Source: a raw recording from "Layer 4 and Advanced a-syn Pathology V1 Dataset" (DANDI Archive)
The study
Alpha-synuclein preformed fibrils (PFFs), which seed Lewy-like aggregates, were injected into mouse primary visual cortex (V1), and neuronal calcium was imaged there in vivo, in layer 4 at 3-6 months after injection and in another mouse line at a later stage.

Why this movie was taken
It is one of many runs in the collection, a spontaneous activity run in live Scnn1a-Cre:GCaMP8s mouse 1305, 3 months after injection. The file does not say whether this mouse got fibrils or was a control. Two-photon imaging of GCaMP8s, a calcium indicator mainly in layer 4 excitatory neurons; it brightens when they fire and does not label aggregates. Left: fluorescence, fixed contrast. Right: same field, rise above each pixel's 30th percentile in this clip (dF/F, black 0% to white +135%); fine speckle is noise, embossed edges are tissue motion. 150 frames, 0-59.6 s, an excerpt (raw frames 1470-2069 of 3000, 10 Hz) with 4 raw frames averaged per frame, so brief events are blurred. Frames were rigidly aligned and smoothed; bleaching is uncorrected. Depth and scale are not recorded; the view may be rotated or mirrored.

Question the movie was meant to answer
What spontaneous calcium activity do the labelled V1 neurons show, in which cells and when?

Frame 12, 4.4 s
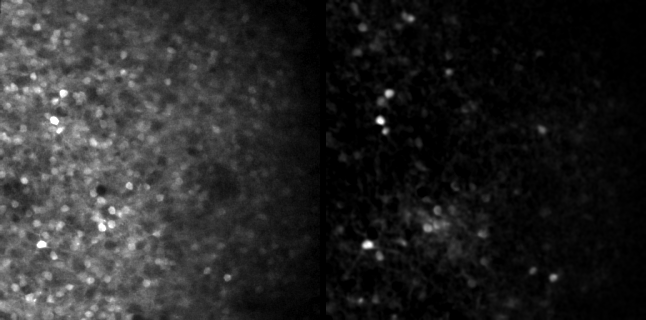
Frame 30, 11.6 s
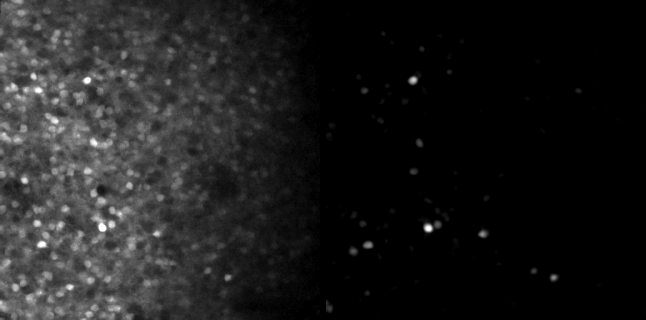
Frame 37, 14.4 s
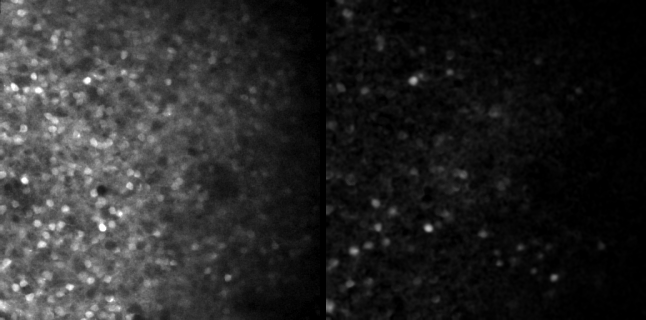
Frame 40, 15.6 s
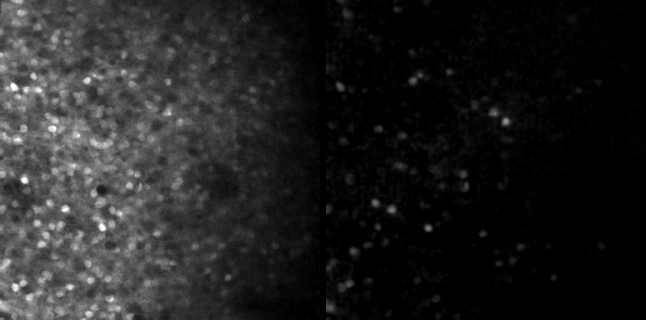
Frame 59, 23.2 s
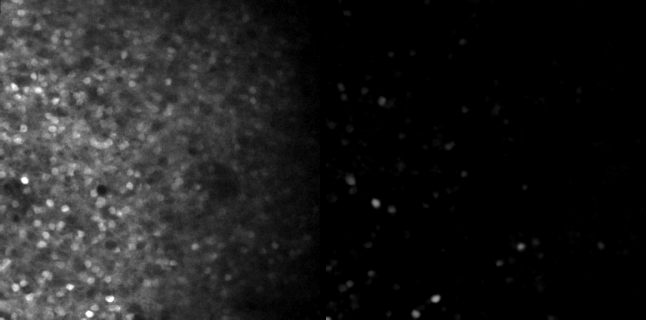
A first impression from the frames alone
A spatially dispersed set of neurons seems to be reinstated about 45-50 s later, including a distant pair outside the patch. Seen: at about 4.4-11.6 s the patch soma, its weaker touching neighbour, the late starter and a dim-side pair are raised together or overlap. At about 52.4-57.6 s cells at the same positions are raised again: both patch neighbours, then the late starter by 55.2-56.4 s, and the dim-side pair. The patch soma again outlasts its neighbour. The notes record only partial re-recruitment near the patch; the distant pair rejoining makes shared local blur a weaker explanation. The far-side responder of the first episode does not clearly return, so the match is incomplete. Established: reactivation of neuronal ensembles in spontaneous activity is described in V1. Inference: a recurrent subnetwork or shared thalamic input. Two episodes in one minute could be coincidence.

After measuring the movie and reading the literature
A few cortical cells switch on together twice
In one minute of spontaneous activity in mouse visual cortex, five picked-out cells lit up together, went mostly quiet, and lit up together again about 45-50 seconds later, but most of the other cells active the first time did not return and the cause cannot be told.

Two limits come first. The tests that would settle this (the whole 3000-frame run, the same cells in other runs, eye and running records) could not be run. And several tests that were run went against a broad reading.

What is seen is firm. Five cells, the patch soma, its touching neighbour, the late starter and a dim-side pair, rise together at about 4-12 s, are mostly quiet in between, and rise together again from about 51-55 s; 5 of 5 return. Footprints match with r 0.94-0.99. The late starter also fires alone at 21-28 s, and the far-side cell hardly returns.

But the five were picked because they return, so their high correlation proves little. Counting every cell active in the first episode, 11 of 38 return, against 5.4 by chance; without the five, 6 of 33, against 4.05 (p 0.20). Rank correlations are null. Graded measures do better: outside the first episode, the 33 unnamed cells co-activate above shifted traces (p 0.0013), exceed local control cells (0 of 3000), and correlate beyond shuffles within 50 px tiles (0.21, p 0.017). After correction for searching window pairs, the tile shuffle still passes (0 of 800), while the circular-shift search does not (p 0.09-0.30). The first-episode windows are not unusual in their own movie.

The effect is concentrated in the lower half of the field; upper-half cells and cells over 90 px from the patch do not pass alone, and neuropil covaries. Onset order is not demonstrably kept. So 'partly re-recruited, mainly in one zone' is fairer than 'a dispersed set reinstated'. I put non-random co-recruitment beyond the five at about 0.65.

Processing did not make it. There is no projection; 0.4 s averaging blurs order only; the excerpt limits us to one repeat; clipping flattens two cells; worst motion lies between the episodes, and a shared focal shift is not supported.

The same set is not testable elsewhere. Generic recurrence above shifted traces appears in 4 of 4 other movies, so this clip is not special.

The cause is untested: common drive to one zone is at least as good as recurrent wiring, and injection status is unknown. The nearest paper opened reports recurring spontaneous ensembles in layer 2/3 of mouse visual cortex. What is left as new is one partial repeat in a mainly layer 4 line; no paper for this dataset was found.

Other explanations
1. Shared visual, eye-movement, locomotor or arousal drive to one zone. For: lower half passes (0 of 2000), upper half does not (p 0.13), neuropil covaries (r 0.52). Against as a blanket rise: local control cells stay lower. No behaviour data. About 0.5.
2. Recurrent subnetwork with stored membership. For: tile-shuffle excess. Against: 27 of 38 do not return, many newcomers, onset order p 0.23. About 0.2.
3. Coincidence plus choice of the best-looking match. For: 6 of 33 unnamed cells, null ranks, shift search p 0.09-0.30. Against: graded tests outside E1. About 0.25.
4. Neuropil or blur. Against: round footprints, neuropil factors 0-1.2. The neighbour touching the soma may be partly contaminated. About 0.05.
5. Focus or motion. Against: residual structure of inactive tissue r 0.10 between episodes, worst alignment at frames 84-89. About 0.03.
6. Projection, averaging or excerpting. Single plane, so no projection. Averaging 4 raw frames (0.4 s) blurs onsets and order but cannot make events 10 s long or 45 s apart. The 60 s excerpt gives only one repeat, and the clip-derived baseline affects sizes. Display clipping (soma and late starter, 40-82% of pixels) flattens tops. None creates the repeat.
7. Fibril effect: not testable, injection status unknown.

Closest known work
Nearest, passages opened: PMC8376248, Long-term stability of cortical ensembles. Same: co-active groups in spontaneous activity of awake mouse visual cortex recur above shuffled data, with some members kept and others changed. Differs: layer 2/3, GCaMP6, many sessions over weeks. Left as new: at most one partial repeat in a mainly layer 4 labelled line, in one minute.
PMC8643497 (passages opened): fibril-seeded mice, layer 2/3 somatosensory cortex; pair correlations raised during whisking, not when stationary. No named set followed.
PMC6737089 (abstract opening only): avalanches in layers 4 and 2/3 of auditory cortex.
PMC6971207 (abstract opening only): layer 4 V1 imaging during stimulus plasticity.

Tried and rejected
- Five-cell correlation 0.76, 0 of 5000: withdrawn as a test because those cells were selected for returning.
- Footprint and focus check of a check: wrong through 8-bit overflow, redone in a check.
- Spont02 registration: best 0.083 against median 0.072, no match.
- Grating run: overlap at (-53,-27) px (0.195, median 0.075). E1 cells more correlated than local controls at two offsets (0 of 2000), not at a third about 3 px away (p 0.55); the positions reach only 0.08-0.26 dF/F. Pair structure carried over at r 0.046, up to 0.013 at wrong offsets. Not used.
- Preserved onset order: Spearman 0.40, p 0.23, 11 cells.
- Uniqueness: 78% of template windows in the main movie also pass the shift test.
- Could not be run: the whole 3000-frame run, other runs with the same cells, eye and running records, injection status.

